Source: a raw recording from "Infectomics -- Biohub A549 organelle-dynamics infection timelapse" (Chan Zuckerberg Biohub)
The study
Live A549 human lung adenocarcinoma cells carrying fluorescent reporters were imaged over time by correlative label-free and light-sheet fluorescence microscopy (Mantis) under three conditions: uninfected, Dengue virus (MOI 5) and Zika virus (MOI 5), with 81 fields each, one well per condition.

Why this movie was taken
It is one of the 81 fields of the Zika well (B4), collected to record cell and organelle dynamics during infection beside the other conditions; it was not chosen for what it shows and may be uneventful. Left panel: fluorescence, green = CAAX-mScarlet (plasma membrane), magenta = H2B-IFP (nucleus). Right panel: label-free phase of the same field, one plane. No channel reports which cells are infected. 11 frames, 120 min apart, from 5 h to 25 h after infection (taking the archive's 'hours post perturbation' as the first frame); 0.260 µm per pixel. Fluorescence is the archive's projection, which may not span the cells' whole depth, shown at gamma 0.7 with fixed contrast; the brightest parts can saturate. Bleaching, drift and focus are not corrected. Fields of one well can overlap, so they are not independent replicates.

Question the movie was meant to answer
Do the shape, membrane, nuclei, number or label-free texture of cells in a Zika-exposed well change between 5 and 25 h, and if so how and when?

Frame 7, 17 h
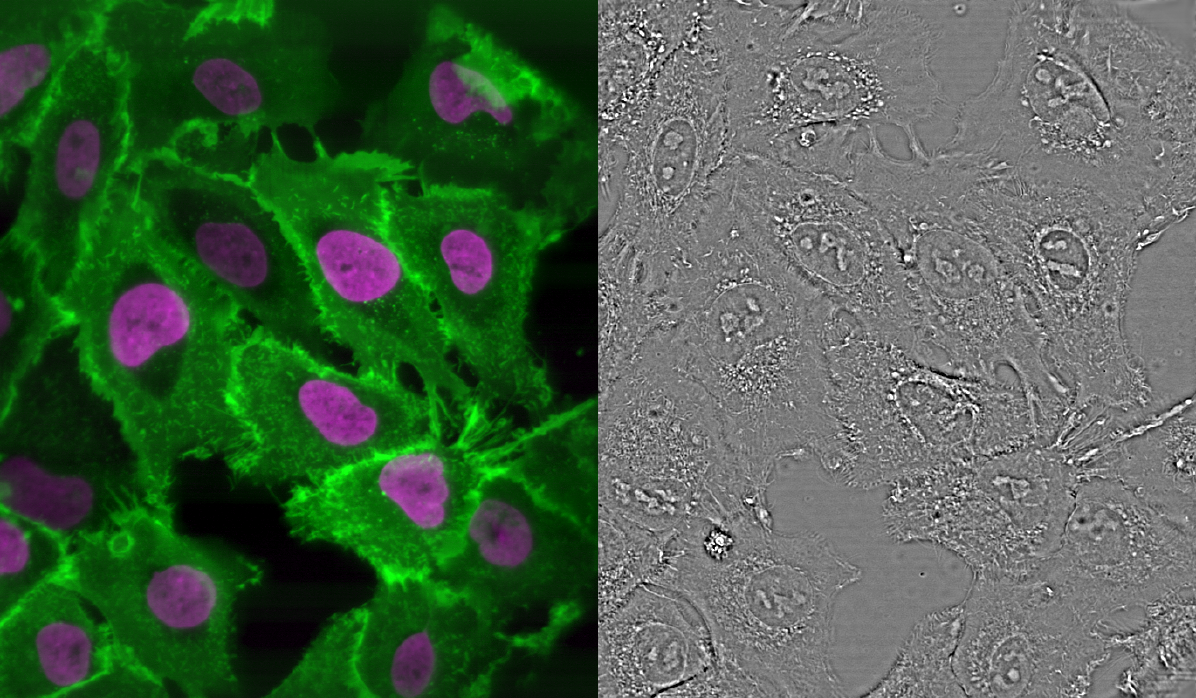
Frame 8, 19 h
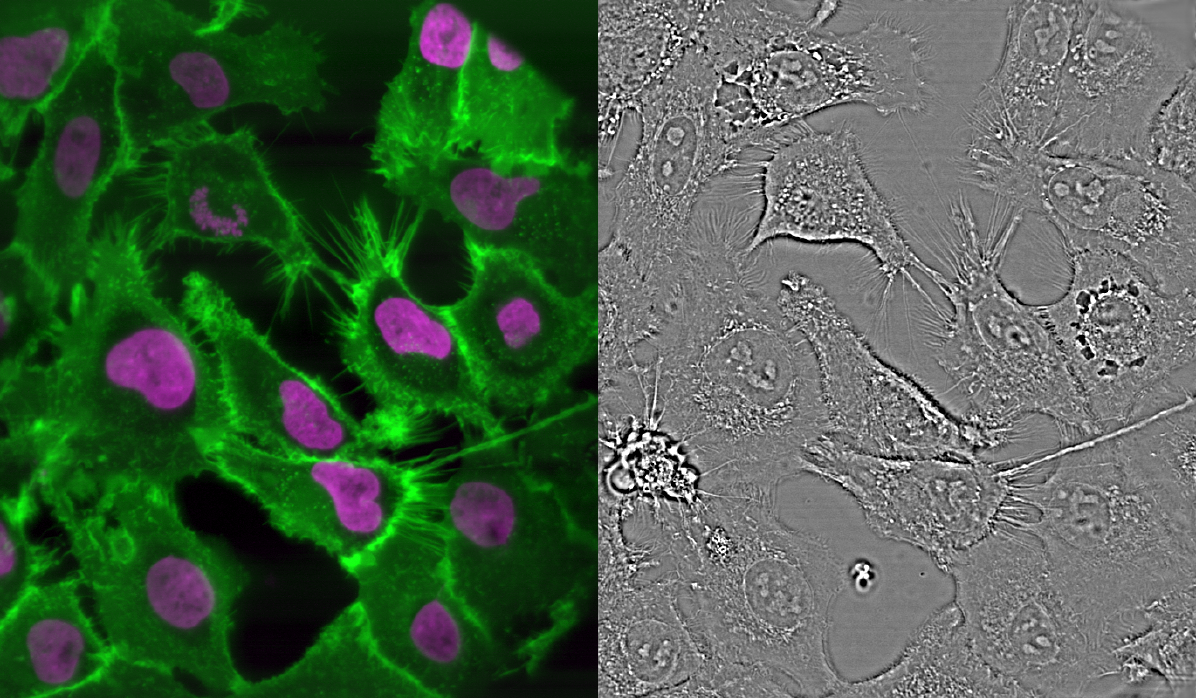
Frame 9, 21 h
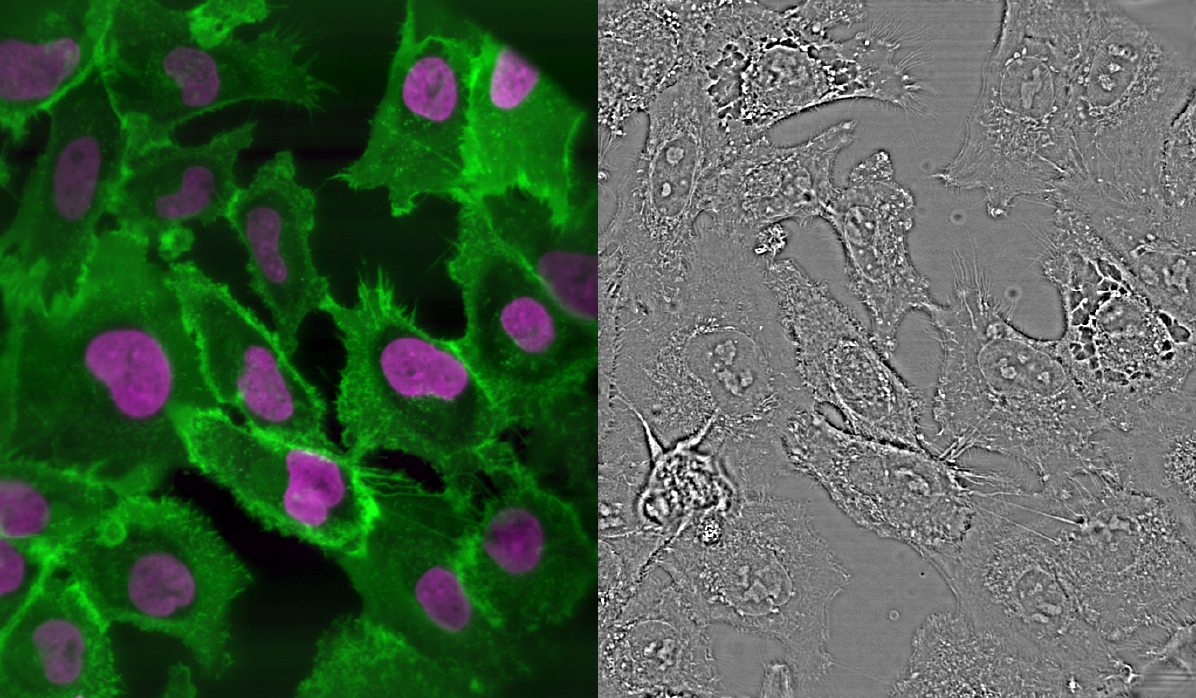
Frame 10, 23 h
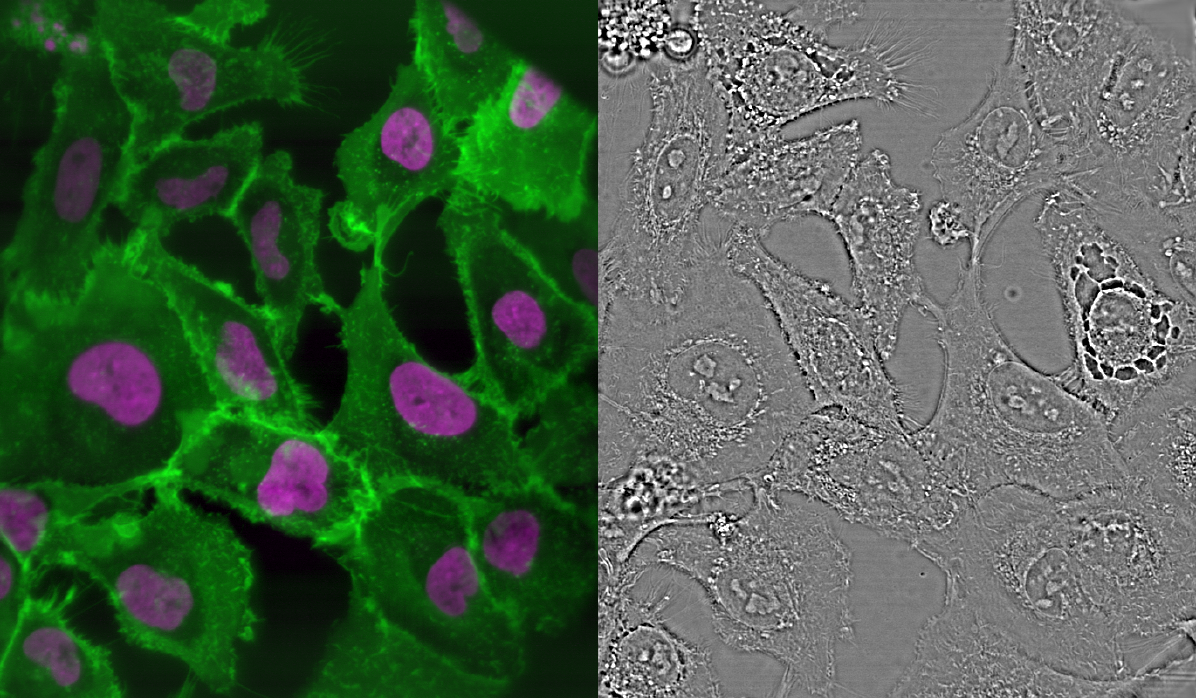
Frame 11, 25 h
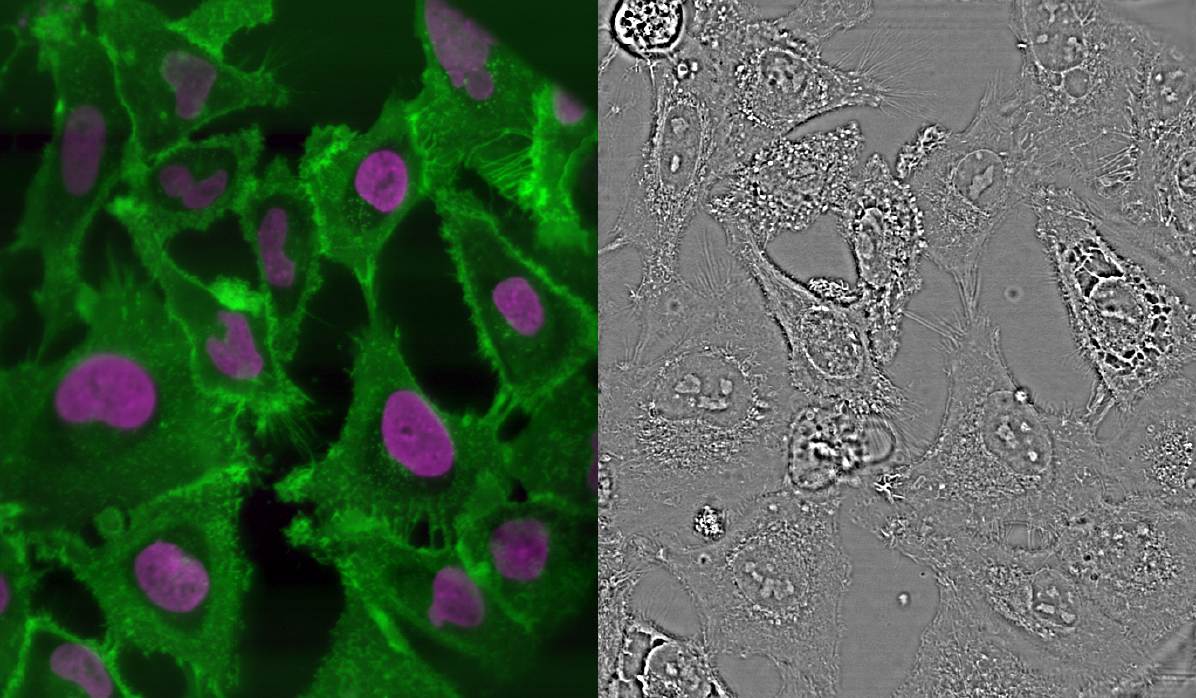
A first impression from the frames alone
Both daughters keep narrow, bent nuclei for at least four hours after division. Seen: after the dim cell divides between 19 and 21 h, both daughter nuclei are curved at 21 h and remain bent at 25 h, one nearly bilobed, while the cytoplasm becomes coarser and more ragged in phase. The division between 5 and 7 h offers a rough comparison: its probable daughters already had compact, unbent nuclei at 7 h. Known: nuclei usually swell and round up early in G1, and Zika replication compartments can sit beside and indent the nucleus. Inference: post-mitotic nuclear reshaping may be delayed, by a perinuclear replication compartment, an abnormal mitosis, crowding or a persistent centrosome/Golgi indentation.

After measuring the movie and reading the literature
Bent, small daughter nuclei in a Zika-exposed well
In a Zika-exposed well, both daughters of one late-dividing cell kept small, bent nuclei to the end of the movie, which few uninfected daughters did, but too few divisions were seen, and no infection marker was present, to say that the virus is the cause.

What could not be tested comes first: no channel marks infection, there is no 3D volume, each condition is one well, and mitosis is sampled every two hours. Any role of the virus is therefore inference.

A dim cell in a Zika-exposed well has an open ring of chromosomes at 19 h and two daughters at 21 h. Both nuclei (2 of 2) are narrow and bent in all three remaining frames, with solidity 0.84-0.91, and stay at 123-139 um2. Three thresholds agree, nothing is saturated, and H2B is shared about as in an uninfected pair. The bending is confirmed in outline. The projection could make a tilted or flattened nucleus look narrow, so size is area only. The coarse texture is real too, but only at 25 h, after bending had begun.

Compared at the same age, 2-4 h after division, 4 of 6 late Zika daughters (three divisions) are bent, against 1 of 12 uninfected daughters (eight divisions, four of them followed by proximity) and 0 of 2 early Zika daughters. An uninfected dim cell also caught as a ring gave smooth daughters. This supports slower rounding in this pair, but the numbers are small and divisions were chosen by eye. One uninfected daughter is just as bent at 0.881, partly meeting the first reader's own condition for refutation. Lack of growth is weaker evidence: 4 of 12 uninfected daughters did not grow at first, and the bent Z3_B Zika pair did grow.

Is it a wider change in the Zika well? Bent nuclei increase late in all three Zika fields and not clearly in the uninfected ones. In the main movie, however, six of the seven late cases are these daughters; without them the fraction is 1 of 33, as at the start. Z3 includes dying cells and a cell two-lobed since 5 h. One undivided neighbour bends past the cut by 25 h and another just misses it. A general late deformation is therefore not established.

A Zika compartment is known to form beside the nucleus around the centrosome and could dent it, yet no distinct body is visible in the hollows. Zika-linked mitotic errors are known in neural progenitors, but laggards or micronuclei were not seen here. Ordinary G1 variation remains nearly as likely as an infection effect.

No source paper exists, and few searches were made; none retrieved daughter nuclear shape in Zika-infected A549 cells. The deciding test is to score every division, and undivided cells, across all 81 fields per well, in 3D, with infection, lamin and centrosome staining.

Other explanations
1. Ordinary early-G1 variation (centrosome/Golgi side, crowding, narrow cells): 35%. For: 1 of 12 uninfected daughters is as bent (0.881) and its sister 0.939, with membrane puncta in the hollow; 4 of 12 uninfected do not grow at first; undivided uninfected nuclei are lobed too (U1 late 0.21). Against: both main sisters bent for three frames; 0 of 4 uninfected daughters with a third frame are.
2. Abnormal mitosis or poor nuclear reassembly in this cell (Zika-linked or sporadic): 15%. For: both bent from first sight. Against: no micronuclei; H2B split like the uninfected pair; an uninfected dim cell with a ring figure gave smooth daughters. Mitosis is not resolved at 2 h.
3. Stressed or dying cells as sole cause: about 5%. For: coarse texture at 25 h, no growth. Against: chromatin not fragmented, cells attached.
4. Artefact: about 5%. Gamma, averaging, threshold and saturation do not produce a stable concave outline in three frames. The projection may omit depth, so a flattened or tilted nucleus could look narrow and small; volume is unknown, and the first reader's 3D refutation test cannot be run.

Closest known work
Nearest opened: PMC5180086 (passages): H2B live imaging of Zika-infected neural progenitors shows laggards, multipolarity, micronuclei and death of progeny. Same: virus, H2B live imaging, division outcome. Different: none of those defects seen here, other cell type, and nuclear curvature is not in the passages read. PMC13517270 (passages): Zika and its NS3 build a compartment at the nuclear periphery around the centrosome with Golgi; no match for kidney/indent/deform/nuclear shape; no daughters followed. PMC10766649 (passages): Zika in A549, SUN2 and replication organelles at 24 h; no match on nuclear shape. Not opened: PMC5303270, PMC9093132 (Zika centriolar foci/spindles, mitotic catastrophe); PMC13761373 (nuclear blebs form mostly within 12 h of mitosis, no virus); PMC6548778 (peroxide in mitosis alters nuclear shape). Left as new: shape followed in daughters of late divisions in a Zika-exposed A549 well, for very few divisions. Kidney-shaped nuclei in flavivirus infection are my recollection, not retrieved.

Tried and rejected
My first version claimed a general late deformation in 3 of 3 Zika fields. Rejected on checking: in the main movie 6 of 7 late bent nucleus-frames are the two daughters. It also said most uninfected daughters grow; 4 of 12 do not in the first interval. Threshold, saturation and gross missegregation checked and rejected as causes. Merged nuclei were split or left out; a Z2 pair dividing by 11 h was dropped after its first frame (0.962/0.936) because the split failed (278/108 um2). First texture script failed, rerun. Sixth movie (Dengue) refused; a folder other9 was on disk (file names listed; view refused), its images not used. No test of significance: one well per condition, frames and fields not independent.

